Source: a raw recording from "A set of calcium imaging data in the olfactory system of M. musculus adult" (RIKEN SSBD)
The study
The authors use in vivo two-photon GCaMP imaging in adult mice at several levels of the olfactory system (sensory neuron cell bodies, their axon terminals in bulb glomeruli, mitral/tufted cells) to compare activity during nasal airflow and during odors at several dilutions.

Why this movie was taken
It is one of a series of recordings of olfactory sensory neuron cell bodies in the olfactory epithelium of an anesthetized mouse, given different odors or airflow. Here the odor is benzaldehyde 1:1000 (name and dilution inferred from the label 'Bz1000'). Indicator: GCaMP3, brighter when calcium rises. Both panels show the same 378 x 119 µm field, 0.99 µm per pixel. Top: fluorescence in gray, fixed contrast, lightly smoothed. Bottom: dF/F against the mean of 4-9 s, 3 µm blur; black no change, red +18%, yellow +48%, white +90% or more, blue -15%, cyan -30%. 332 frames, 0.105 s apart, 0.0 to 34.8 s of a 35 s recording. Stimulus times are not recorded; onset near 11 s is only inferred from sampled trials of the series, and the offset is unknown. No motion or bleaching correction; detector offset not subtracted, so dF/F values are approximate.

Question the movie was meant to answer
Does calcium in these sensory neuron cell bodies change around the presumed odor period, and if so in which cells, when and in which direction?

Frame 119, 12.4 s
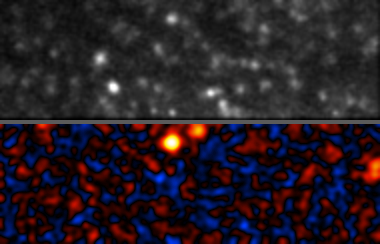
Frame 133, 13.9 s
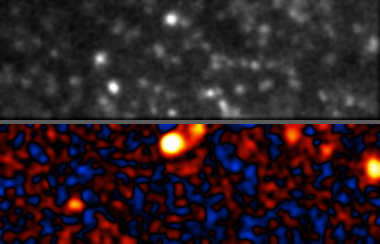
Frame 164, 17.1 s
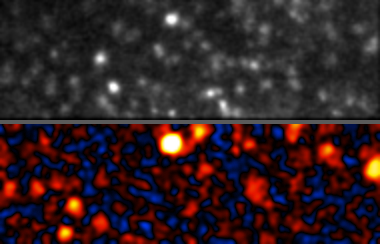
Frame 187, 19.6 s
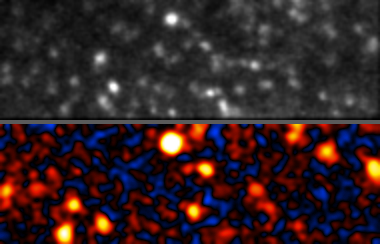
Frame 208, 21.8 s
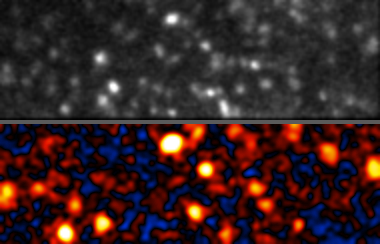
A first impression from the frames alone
Last on, last off: recruitment order is the opposite of what a simple low-affinity explanation predicts. Seen: the first sites rise at 11.2-11.8 s and decline from about 21 s. The chain cells and several others become clear only at 17-24 s, keep climbing after 21 s and are still near +40-55% at 34.8 s. Established: if one shared odor concentration rises and falls, a receptor with a higher threshold should switch on late but off early. Inference: the notes' suggestion that late cells have lower-affinity receptors cannot by itself explain their persistence. Something that delays both limbs is needed: locally slow odor entry and clearance in mucus, an active metabolite, slow transduction or spiking, or slow somatic calcium removal.

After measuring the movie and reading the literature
Late smell cells keep rising after others fade
In one benzaldehyde recording, 12 of 19 responding spots in a mouse's nose lining lit up seconds after the first ones, and 4 of the 19 were still brightening while the first ones faded, which no responding spot did (0 of 27) when the same patch was given two other odors or plain air; why is untested.

What could not be tested comes first: there is one benzaldehyde trial, no dose series, no stimulus trace and no odor measurement, so the cause is inference.

Sensory neurons that share one odor pulse and differ only in threshold should switch on and off in nested order, the most sensitive first on and last off. Here the order is reversed. Of 19 responding sites, 5 reach half-height by 13.2 s and 12 only after 17 s. Fitted onset and turn-down rise together, rho 0.77. But late does not always mean persistent: prompt cells turn down at 19-21 s, five later ones at 23-24 s and then decay, and six at 29-34 s. Without any model, 4 of 19 sites still rise at 25-30 s, against 0 of 27 in amyl acetate, valeraldehyde and airflow. Drift-corrected raw fluorescence shows the same in those four, so projection, blur or color scaling did not make it. A few weak late sites occur in other movies, including (54,52) in valeraldehyde.

Amyl and valeraldehyde cells turn down at 20-22 s, which places the offset near 20-21 s and argues that prompt benzaldehyde cells fall because stimulation ends.

The first reader's logic holds in part. Low affinity with fast cells fails for the four. Low affinity with slow calcium removal accounts for (205,45), using a time constant near that of the same soma in airflow. For very late cells a shared concentration fits fairly only at 20-60 s and predicts too early a rise in 6 of 8. Where the soma's own decay is known, 2 of 3 late cells need drive until about 33 s and 1 of 3 does not; the one prompt cell tested has almost none by 24-26 s. Those decay constants hold after drift correction, 16 and 11 s, but one of the two, (54,52), is also fitted fairly by a shared slow tail.

The best reading, at about even odds, is a drive that grows slowly and outlasts the odor. It looks chemical because it depends on the odor, but that is inferred. Retained benzaldehyde and a nasal product are equal candidates. The nearest work opened is a preprint (PMC13684750) on OSN responses delayed by metabolism, on a scale of 50-200 ms in glomeruli. What remains new is a delay of seconds and a continued rise in a few cell bodies. The source paper could not be read; the file name suggests that its Figure 1C may plot this trial.

Deciding tests: repeats, dilutions, varied pulse length, direct application of benzoic acid and benzyl alcohol, and enzyme block.

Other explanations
1. Low affinity alone with fast cells and a shared falling concentration: cannot give the 4 of 19 sites still rising at 25-30 s. Below 5%.
2. Low affinity or a slow concentration tail plus slow somatic calcium removal: about 30%. For: fits (205,45), turn-down 23.1 s predicted, 23.5 s seen, and the 23-24 s group; fits very late cells fairly at tau 20-60 s; (54,52) fits at tau 15.8 s. Against: measured tau 11-16 s in 2 of 2 testable very late cells; the predicted 25% rise is 1.2-4.6 s early in 6 of 8 cells, correct in 2 of 8.
3. Slow intrinsic transduction or spiking: about 12%. For: most late cells respond clearly only in Bz, so this is uncheckable for them; (54,52) is late in valeraldehyde too. Against: (205,45) and (269,83) half-rise at 14.2 and 14.8 s in airflow against 18.3 and 22.0 s in Bz, though airflow may act by another route.
4. Early cells adapt while odor stays: about 5%. Against: common turn-down near 20-21 s in other odors too.
5. Drift, focus, bleaching, blur or display: below 3%. The rises survive in drift-corrected gray. The 3 µm blur spreads neighbours, which affected (216,65) only, as far as found.
6. Patchy mucus entry: not excluded. No spatial order (p=0.72), but cells lie 20-45 µm apart and n=19.

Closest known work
Nearest: PMC13684750 (preprint, opened by passages). In awake mice, OSN responses to esters and aldehydes in acid-sensitive glomeruli are delayed because nasal enzymes make the acid; sensitivity does not explain the delay. Same: delayed responses to an odorant class that includes aldehydes, simple affinity rejected. Differs: delays 50-200 ms against seconds; glomeruli, not somata; no benzaldehyde or rise after offset in the passages returned. Left as new: seconds-long delay and continued rise in a minority of somata for one odor, in one trial.
PMC5579037 (opened by passages): cites Nagashima et al. for conversion of aldehydes and esters in mouse mucus; acetophenone is converted to a stronger ligand; no such time course seen.
PMC7335155 (opened by passages): OSN soma imaging; no last-on, last-off result in passages read.
PMC7073388 (opened by passages): homologous glomeruli have similar onset, rise and decay after 1 s odor.
PMC3499765 (not opened, abstract opening only): fly OSN dynamics depend on receptor type.

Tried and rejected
Drift, repeated frames, display and bleaching. A spatial front: no order found. The apparent fast amyl response of (216,65), which would have excluded intrinsically slow cells: spill from a cell 8 px away. Shared concentration with tau up to 12 s: squared error 2.67 against 0.94 for a private slow stage with more parameters; raising the cap to 60 s brought it near noise, so the claim that slow calcium removal is excluded was dropped. The claim that all late cells outlast the odor was narrowed: five turn down at 23-24 s and decay, and 1 of 3 tested needs no lasting drive. The pixel-count control in a check included background-subtraction halos and was not used. A check crashed after the slope counts; its second part was rerun as a check.

